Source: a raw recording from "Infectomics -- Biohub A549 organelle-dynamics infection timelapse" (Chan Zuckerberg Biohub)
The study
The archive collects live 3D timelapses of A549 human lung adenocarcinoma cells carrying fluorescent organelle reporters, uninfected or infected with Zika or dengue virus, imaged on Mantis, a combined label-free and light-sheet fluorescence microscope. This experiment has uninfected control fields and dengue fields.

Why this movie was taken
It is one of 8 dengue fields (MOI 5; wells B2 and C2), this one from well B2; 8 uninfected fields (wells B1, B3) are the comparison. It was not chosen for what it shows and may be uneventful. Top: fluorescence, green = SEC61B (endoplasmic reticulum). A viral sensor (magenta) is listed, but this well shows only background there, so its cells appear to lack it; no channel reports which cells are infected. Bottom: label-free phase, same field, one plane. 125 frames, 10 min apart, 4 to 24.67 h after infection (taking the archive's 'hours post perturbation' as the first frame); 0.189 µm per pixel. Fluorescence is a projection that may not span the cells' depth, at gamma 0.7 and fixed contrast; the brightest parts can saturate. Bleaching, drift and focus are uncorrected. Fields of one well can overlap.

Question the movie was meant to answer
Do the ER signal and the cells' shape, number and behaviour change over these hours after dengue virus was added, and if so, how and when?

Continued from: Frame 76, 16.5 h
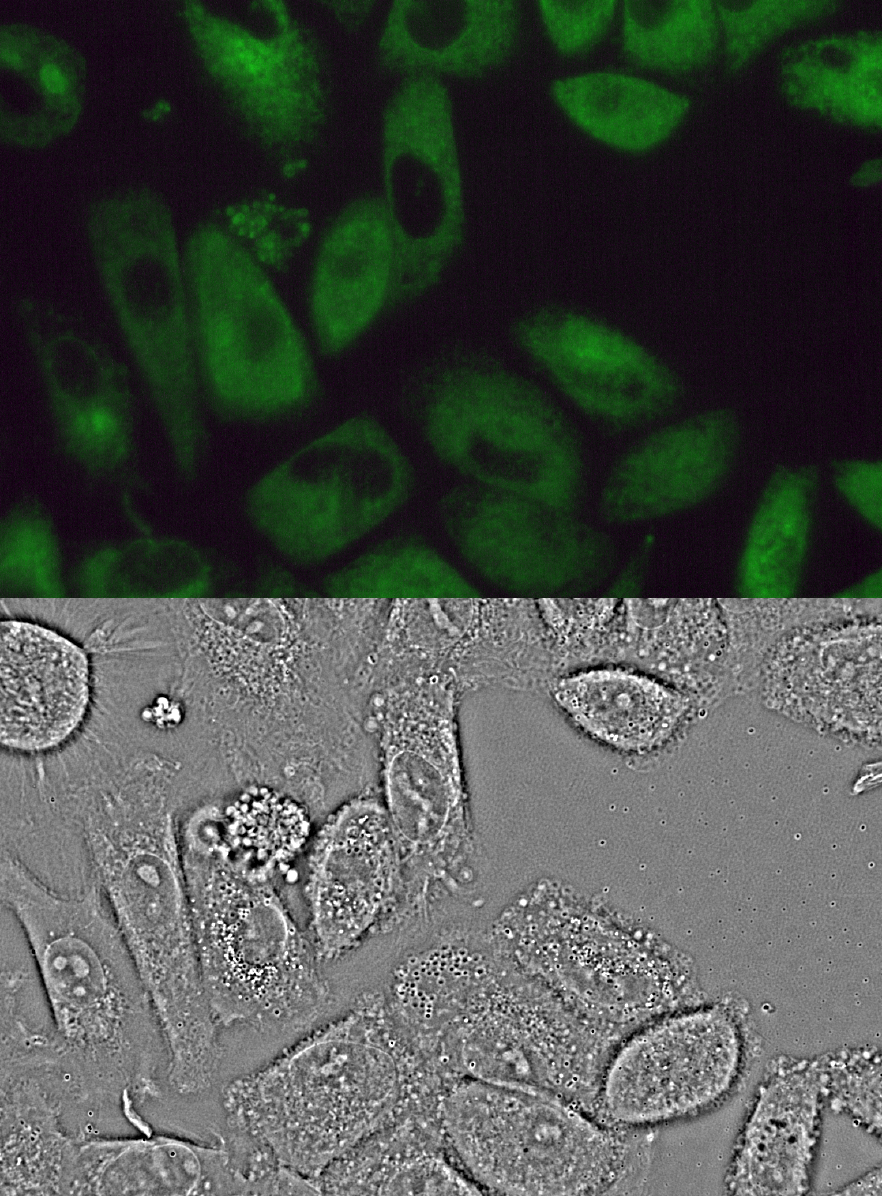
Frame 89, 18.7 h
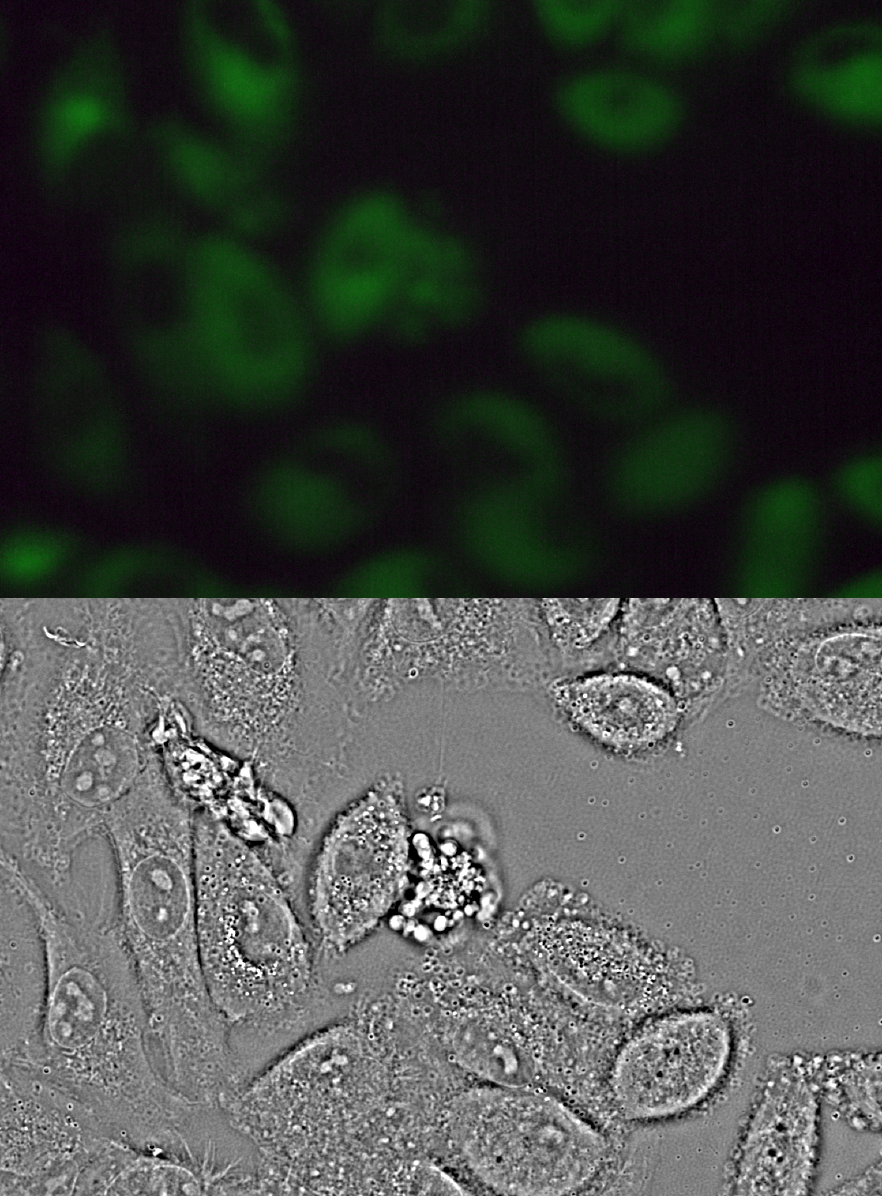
A second full-view death takes the elongated cell bordering the gap, probably the cell beneath the triangular cell. It is spread, with an ordinary SEC61B network and sharp nuclear void, at 17.7 h. Ten minutes later it is a blebbed mass recoiled toward the central cells, and long strands, probably retraction fibres, mark its former upper contacts. Discrete SEC61B-filled blebs at 18.3 h fit apoptosis. Two such deaths within about two hours could suggest late dengue damage, but sporadic death remains possible. The first corpse stretches into ragged, dimmer remains.

The upper-left cell probably divides. At 16.7 h it is a blebbing body joined to another at the field's edge; by 16.8 h it has respread, with a second SEC61B-positive cell just showing beside it, and its nuclear void is clear by 17.0 h.

This daughter's ER then gathers beside the nucleus into a patch that brightens by about half from 17.0 to 17.5 h. A cell in the lower-left corner carries a similar, intense patch by 18.0 h. Flaviviruses can concentrate ER there, but so can polarity or rebuilding of ER after mitosis. The newcomer's patch instead fades, arguing against a fixed viral compartment. Other cells still pile ER against crescent-shaped nuclei, as at 4 h. SEC61B blurs at 18.7 h through defocus; phase stays sharp.

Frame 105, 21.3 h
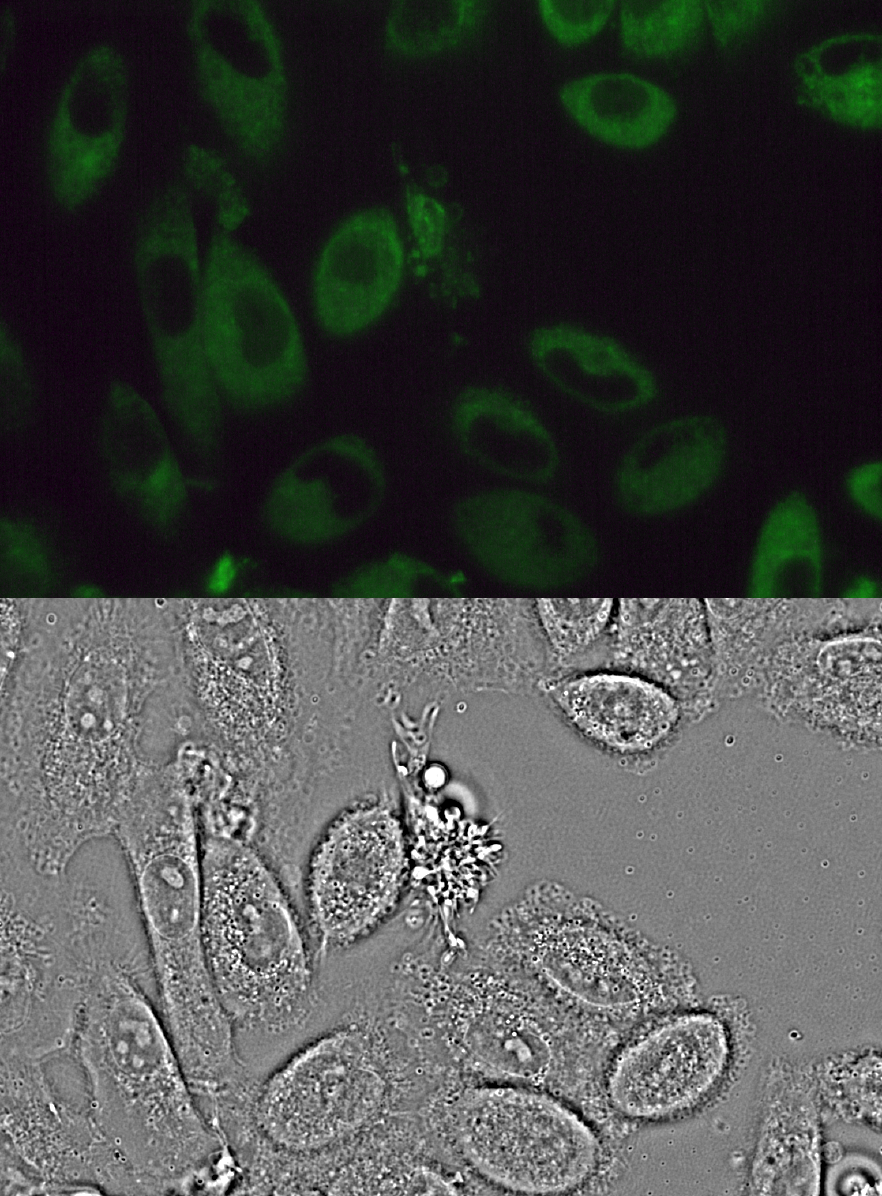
A third cell with an intact nucleus dies, now at the lower edge, while the two earlier corpses break down further. SEC61B still outlines the lower-edge cell's nucleus at 19.0 h; ten minutes later only SEC61B-filled blebs lie there, shrinking to a bright remnant, as in apoptosis. Clustered deaths make late dengue damage more plausible without establishing it.

The first corpse keeps its dense, sharply contrasted mass until 20.8 h, loosens at 21.0 h and is a pale vesicular remnant by 21.3 h, with dim, granular SEC61B. This loss fits secondary necrosis, in which failing membranes release cell contents, though much of the mass could have detached. The second corpse turns spiky, extends ragged arms and carries a smooth, balloon-like bleb by 20.8 h; its SEC61B persists mainly along the upper arm.

The upper-left cell's nucleus and ER swap sides by 20.2–20.5 h, probably through repolarization, and the lower-left corner cell's intense ER patch halves in brightness between 20.0 and 20.5 h. Both behave as mobile ER piles more than fixed viral compartments, although viral compartments can also move. The newcomer narrows and crawls on toward the lower edge. Sharp SEC61B at 18.8 h confirms the earlier defocus; ER piles and indented nuclei persist without a clear dengue-specific change.

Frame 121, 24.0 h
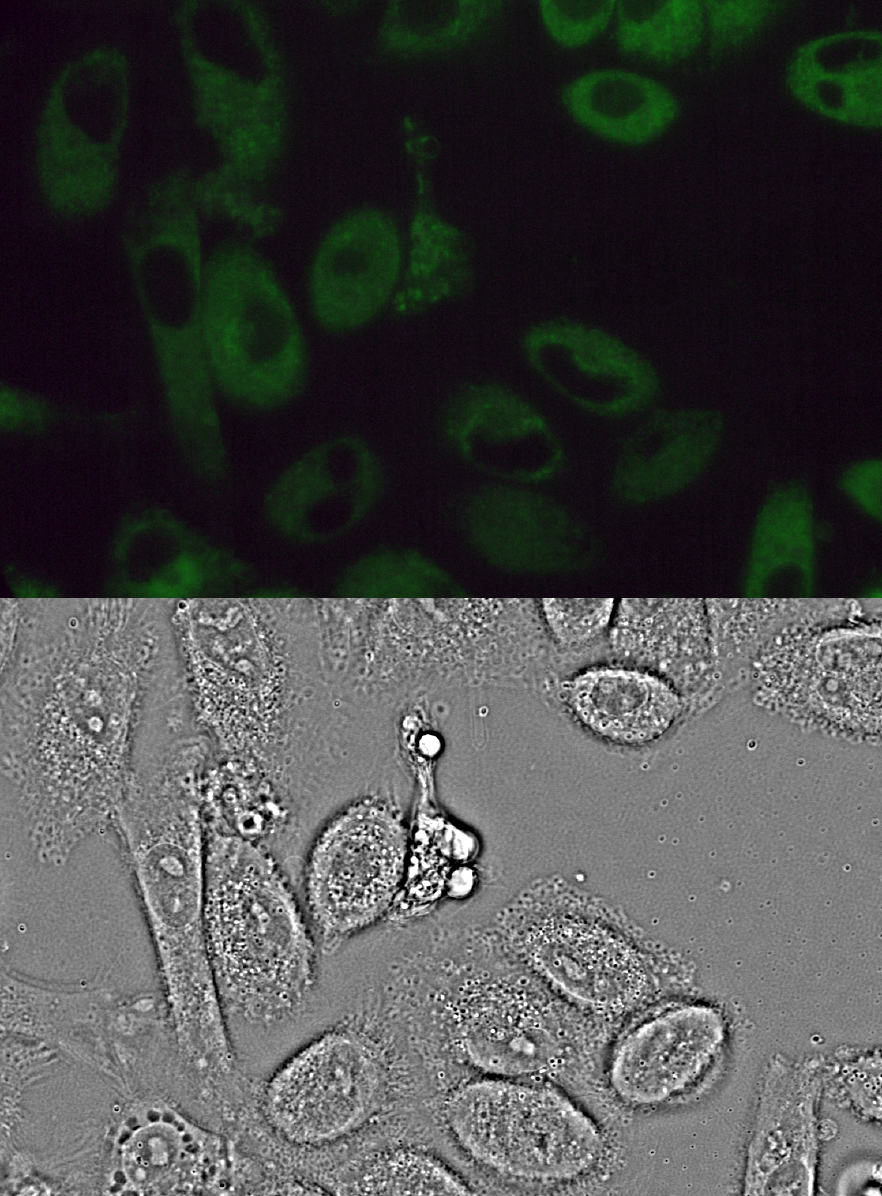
Two surviving cells form vacuole-like spaces while the corpse beside the open gap compacts. The newcomer at the lower left shortens from a tapered crawler to a rounder attached cell by 23.2 h, and a partial ring of dark round bodies, about 2–3 µm wide, surrounds its nucleus from 23.3 h. Their contrast, opposite to that of nucleoli, suggests fluid-filled vacuoles, perhaps macropinosomes or swollen endosomes. By 24.0 h faint SEC61B strands run between the bodies along the cell's outer margin, so ER surrounds at least some; dilated ER is less likely but not excluded. Stress or infection could contribute, but neither is reported.

The upper-right cell gains a new round, SEC61B-free space in its ER pile. It is faint at about 3 µm wide near 21.3 h and nearly 5 µm by 23.2 h, with a dense core in phase. Because it appears and deepens beside the existing nuclear void, it is more likely a vacuole, perhaps holding engulfed debris, than an old second nucleus; a nuclear lobe or micronucleus coming into depth is possible.

The gap-side corpse pulls in its spikes by 22.7 h, leaving a dense wedge with smooth balloon-like blebs and granular SEC61B. The first corpse stays a vesicular remnant, and the lower-edge remnant disappears by 21.7 h. The oval neighbour's nuclear void shows again along one side from about 22.8 h. SEC61B dims across most cells, fitting bleaching.

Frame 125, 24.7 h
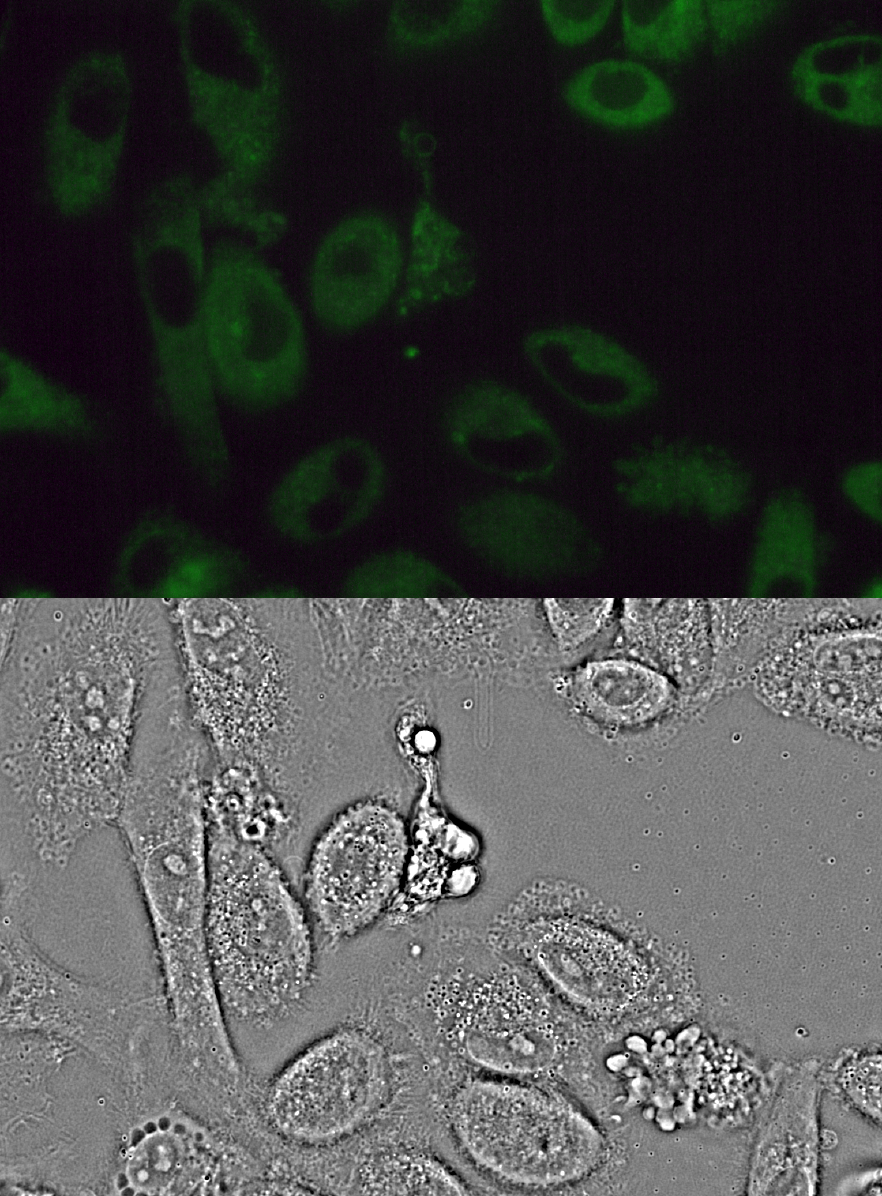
The compact oval cell beside the central group probably enters apoptosis, the third death here seen in full view; the lower-edge cell and probably the lower-left cell died earlier, partly outside the field. At 24.0 h it is smooth-rimmed, its dim SEC61B still leaving a blurred nuclear void along one side. Ten minutes later it has contracted into a blebbing mass with radiating strands, probably retraction fibres. Large balloon-like blebs push out by 24.3–24.5 h, then a crowd of smaller ones by 24.7 h, as expected when actomyosin contraction drives cytoplasm through a weakened cortex. SEC61B extends into the fringe, so ER is carried into blebs. It briefly forms two lobes, so blebbing mitosis is not excluded, but no smooth sphere or separate daughters appear.

The gap-side corpse barely changes, while ring-like SEC61B still outlines some of its blebs. The newcomer keeps its probable vacuoles, and the upper-right cell keeps its new SEC61B-free space.

Late deaths fit dengue damage, but surviving cells show no clear virus-specific ER change, and an infection marker is needed to decide.

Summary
SEC61B marks the ER, one membrane continuum from nuclear envelope to peripheral tubules, on which dengue is known from other work to replicate. From 4 to about 10 h, the attached A549 cells crawled and ruffled with an ordinary ER. Brief ruffles formed with little ER inside, but ER entered a lobe that persisted from 8.5 h and withdrew with a released tail at 12.0–12.2 h. The lower-right cell divided at about 10.3 h, its daughters respreading by 10.7 h; the upper-right cell at 9.7 h and the upper-left cell at 16.7 h probably divided too, each with a second body at the field's edge.

Deaths came later. A lower-left cell recoiled out of view at 13.7 h and probably died, blebs appearing at that edge by 14.0 h. Attached cells in full view contracted and blebbed at 15.7, 17.8 and 24.2 h, and one at the lower edge at 19.2 h. SEC61B stayed in the blebs, as expected in apoptosis; the first full-view corpse lost density between 20.8 and 21.3 h, probably through secondary necrosis. Surviving cells kept ER networks and nuclear outlines.

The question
Partly. Shape and behaviour changed throughout, and deaths clustered after 13.5 h: three in full view and two partly outside, against three probable divisions. Three uninfected fields from well B1 also show blebbing deaths, at least three in all and none recognised before 19.7 h, so late death alone is not a sign of dengue. The dengue field has more and earlier ones, which fits virus damage, but counts are small, the wells differ, and migration across the edges confuses cell number.

SEC61B dimmed to about a fifth of its starting level here and to about a fifth to a quarter in the uninfected fields, with the same time course, so dimming is mostly bleaching and not evidence of infection. In other work, a dengue protease reporter in U2OS cells turned on from about 8 h and perinuclear ER signal rose over 20 h [PMC9640912], and flaviviruses gathered ER beside the nucleus, from about 16 h in Zika-infected HeLa cells [PMC10754076]. Two cells here formed bright juxtanuclear ER patches at 17.5–18.0 h, after which one moved round the nucleus and one faded by 20.5 h. They are candidates, but one followed a probable division, and ER piles and indented nuclei were present at 4.0 h. No sustained virus-specific ER change was clear; attribution needs an infection marker.

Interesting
1. The upper-right cell gained a round SEC61B-free space beside its nucleus, first faint at 21.2 h and about 5 µm wide by 23.2 h, with a dense core in phase. Its late appearance argues against a second nucleus left by the 9.7 h division. An engulfed fragment or vacuole is most likely; a nuclear lobe or micronucleus is possible. Appearance fairly certain, identity not; test with chromatin and endolysosomal markers.

2. The oval cell that blebbed at 24.2–24.7 h lost its clear SEC61B nuclear void by about 12 h, stayed compact, and showed a partial void again from about 22.8 h. This could be a long stressed state before death, or simply ER above a thick cell's nucleus, which the returning void favours. The sequence is fairly certain, the link weak; test with full-depth imaging, a caspase reporter and a cell-cycle reporter, across both conditions.

3. The newcomer formed a perinuclear ring of probable vacuoles at 23.3–24.7 h, with SEC61B strands between some. Uninfected cells in well B1 also carry dark round vacuoles, one ringing its nucleus at 4 h, so these are not specific to dengue. Swollen endosomes, macropinosomes or, less likely, dilated ER could explain them; test with dextran uptake, endolysosomal and ER-lumen markers, and viral antigen staining.

